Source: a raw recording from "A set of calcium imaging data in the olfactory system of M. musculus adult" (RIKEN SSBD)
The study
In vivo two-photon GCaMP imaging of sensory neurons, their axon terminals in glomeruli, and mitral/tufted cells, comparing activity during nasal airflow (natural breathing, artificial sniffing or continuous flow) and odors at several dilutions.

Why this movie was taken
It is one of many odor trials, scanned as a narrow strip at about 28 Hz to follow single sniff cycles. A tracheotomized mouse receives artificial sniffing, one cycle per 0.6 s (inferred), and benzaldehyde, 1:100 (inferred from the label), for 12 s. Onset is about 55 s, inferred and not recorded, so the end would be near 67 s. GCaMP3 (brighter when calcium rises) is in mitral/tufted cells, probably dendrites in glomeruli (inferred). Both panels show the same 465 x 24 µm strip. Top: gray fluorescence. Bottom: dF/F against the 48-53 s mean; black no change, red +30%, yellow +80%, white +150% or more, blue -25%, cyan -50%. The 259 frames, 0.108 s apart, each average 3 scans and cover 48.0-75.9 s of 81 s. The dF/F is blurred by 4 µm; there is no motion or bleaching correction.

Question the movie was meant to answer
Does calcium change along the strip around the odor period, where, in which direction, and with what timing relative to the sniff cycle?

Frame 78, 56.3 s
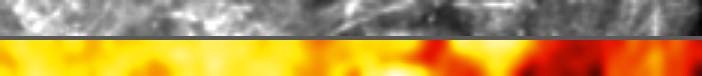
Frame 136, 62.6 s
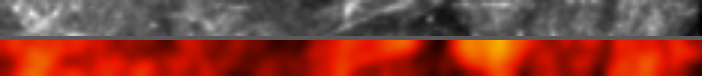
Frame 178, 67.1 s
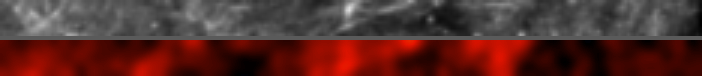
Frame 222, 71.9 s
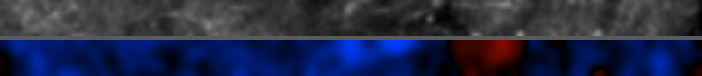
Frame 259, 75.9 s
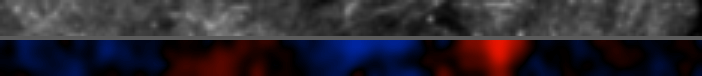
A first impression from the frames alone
Delayed excitation of one tuft patch, seconds after its odor response has ended. Seen: this patch is at about its pre-odor mean at 67.9-69.5 s. It rises weakly at 70.3-71.0 s and strongly at 72.7-74.3 s, while neuropil on both sides is at or below its mean. The borders are sharp and match the patch that responded to odor. Earlier notes report sniff-linked crests on the raised level, and a smaller late rise in three repeat trials. Known: external tufted cells can burst intrinsically, and adapted inhibition can leave rebound. Inference: a delayed, glomerulus-specific excitation or loss of inhibition fits better than lingering odor, because calcium first returned to its mean. Slow local focus drift or a late change in airflow drive is not excluded.

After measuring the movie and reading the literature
Late glow in a patch that fluctuates anyway
A small patch of nerve-cell branches in a mouse's smell centre brightens again about five seconds after an odor ends, but in all four repeats the same patch also brightens and dims before the odor, so the late glow may be ongoing activity rather than a delayed reply to the smell.

The tests that would settle the cause (blank trials, other odors, a reference dye, sensory-terminal imaging) could not be run. What follows is a confirmed event with an untested cause, from four repeats of one odor in one field.

A mouse smells benzaldehyde for about 12 s while air is drawn through its nose every 0.6 s. Most of the imaged mitral/tufted dendrites brighten, adapt, and fall to or below their starting level when odor ends near 67 s. One patch, about 44 µm wide beside a dark gap, differs. In movie 3 it returns near baseline (+0.03 at 69 s), reaches +0.08 by 70.5 s and about +0.18 from 73 to 74.5 s, while its neighbours stay at or below zero. Landmark dots at its edges do not brighten and the gain map follows the odor response (r 0.91) rather than image gradients, so focus or movement is unlikely, though axial position was not measured. The sniff floor and crests both rise. Blur and averaging could not make it; normalisation exaggerates it, because the patch began dimmest in this trial.

The first reader saw a delayed network response to odor. The patch, however, is already restless. In 4 of 4 movies it is the most variable place along the strip before odor, and in 4 of 4 that pre-odor fluctuation has the same outline as the late glow (r 0.78-0.92). Its upper and lower rows agree at r 0.93-0.97.

Several results go against calling it all spontaneous. In 3 of 4 movies the late maximum and the largest late rise exceed anything in that trial's pre-odor window; in trial 2 the largest pre-odor rise was only 0.026 against 0.132 late. The rise has the same sign in 4 of 4. Three trials peak near 73-74 s (post hoc p 0.017), but all four together show no locking (p 0.40). Movie 3's late brightness is the highest of all. Part of the rise in trials 1, 2 and 5 is recovery from a post-odor low.

I lean to spontaneous activity of one glomerulus-like unit plus recovery (about 0.55), over an odor-linked delayed component (about 0.30). About 7 s of pre-odor data per trial is thin. That the unit is one glomerulus and the signal neuronal is inference. The nearest paper opened, PMC8059884, shows spontaneous glomerular transients in mitral/tufted dendrites; PMC3578271 reports OFF responses and rebound, but no spontaneous neuropil transients. What would be new is only the seconds-long delay, and that is not established. The likely source paper could not be read.

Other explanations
1. Odor-triggered delayed excitation or disinhibition of this patch, possibly on top of spontaneous activity (first reader). For: all the items under 'against' above, and a larger sniff swing in movie 3 (0.08 to 0.13) and trial 5 (0.08 to 0.12), little change in trials 1 and 2. Against: same-footprint fluctuation before odor in 4 of 4; four-trial time locking not shown (p 0.40); trial 5 peaks late and stays within its pre-odor range. About 0.30.
2. Recovery from post-odor undershoot alone. For: the patch is below baseline at 68.5-70 s in 3 of 4 (trials 1, 2, 5), and the mid-left tuft also recovers. Against: overshoot in 3 of 4, and no undershoot in movie 3 by dF/F. About 0.08.
3. Lingering or returning odor, or changed airflow. Against: other odor-responsive regions stay at or below baseline and sniff rate stays 1.66-1.70 Hz. A very sensitive glomerulus is not excluded. About 0.03.
4. Focus drift. Against: landmark dots at the patch edges do not brighten and the gain map does not follow image gradients. Axial position was not measured directly. About 0.03.
5. Vessel or blood-volume change beside the dark gap. Against: the gap is flat. About 0.01.

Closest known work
Nearest: PMC8059884, opened. Simultaneous glutamate and calcium imaging from one glomerulus shows matching spontaneous transients without odor (Fig. 6F caption read, figure not seen), and prolonged post-odor glutamate in some glomeruli. Same: spontaneous glomerular signals in mitral/tufted dendrites. Left as new: only a rise that begins seconds after return to baseline, not found in the passages read.
PMC13116878, opened: ongoing calcium fluctuations and glomerulus-specific basal activity, partly airflow-driven. Differs: awake, indicator not restricted to mitral/tufted cells, no post-odor measurement in passages read.
PMC3578271, opened: OFF responses (2% of glomerular regions) and rebound after odor inhibition. Differs: OFF responses are tied to offset, and the patch here was odor-excited. It also reports NO spontaneous neuropil transients except with deep breaths, which speaks against my reading, though with bulk-loaded dye.
PMC7244196, opened: glomerulus-specific infra-slow activity, but in the accessory bulb.
PMC6597857, opened: baseline of single mitral/tufted cells could fluctuate over a trial under artificial inhalation; somata.
PMC6175855 and PMC5951802, opened: prompt ending or habituation; no late rise in passages read.
PMC3761593 was not in the open collection.

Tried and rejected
Noise: rejected (late level about 7 pre-odor SDs; upper and lower rows agree). Lateral motion, spliced frames, saturation: no support. Crests only: rejected, troughs rise too. Changed sniff rate: rejected. Four-trial time locking: not shown, p 0.40; dropping trial 5 post hoc gives p 0.017, not independent evidence. First slow-SD comparison leaked odor onset through the filter and was replaced. My first draft gave a wrong patch width (15 µm; about 44 µm is right) and understated that late rises exceed pre-odor rises in 3 of 4 movies; its probability was lowered from 0.65 to 0.55.
Data handling: the dF/F blur (4 µm) and three-scan average are too small and short to create a 44 µm, seconds-long event. Normalising to 48-53 s did inflate movie 3, but the rise is also in the gray panel. A single 24 µm strip cannot show the whole structure, and the excerpt omits 0-48 s and 76-81 s, so spontaneous statistics rest on about 7 s per trial.

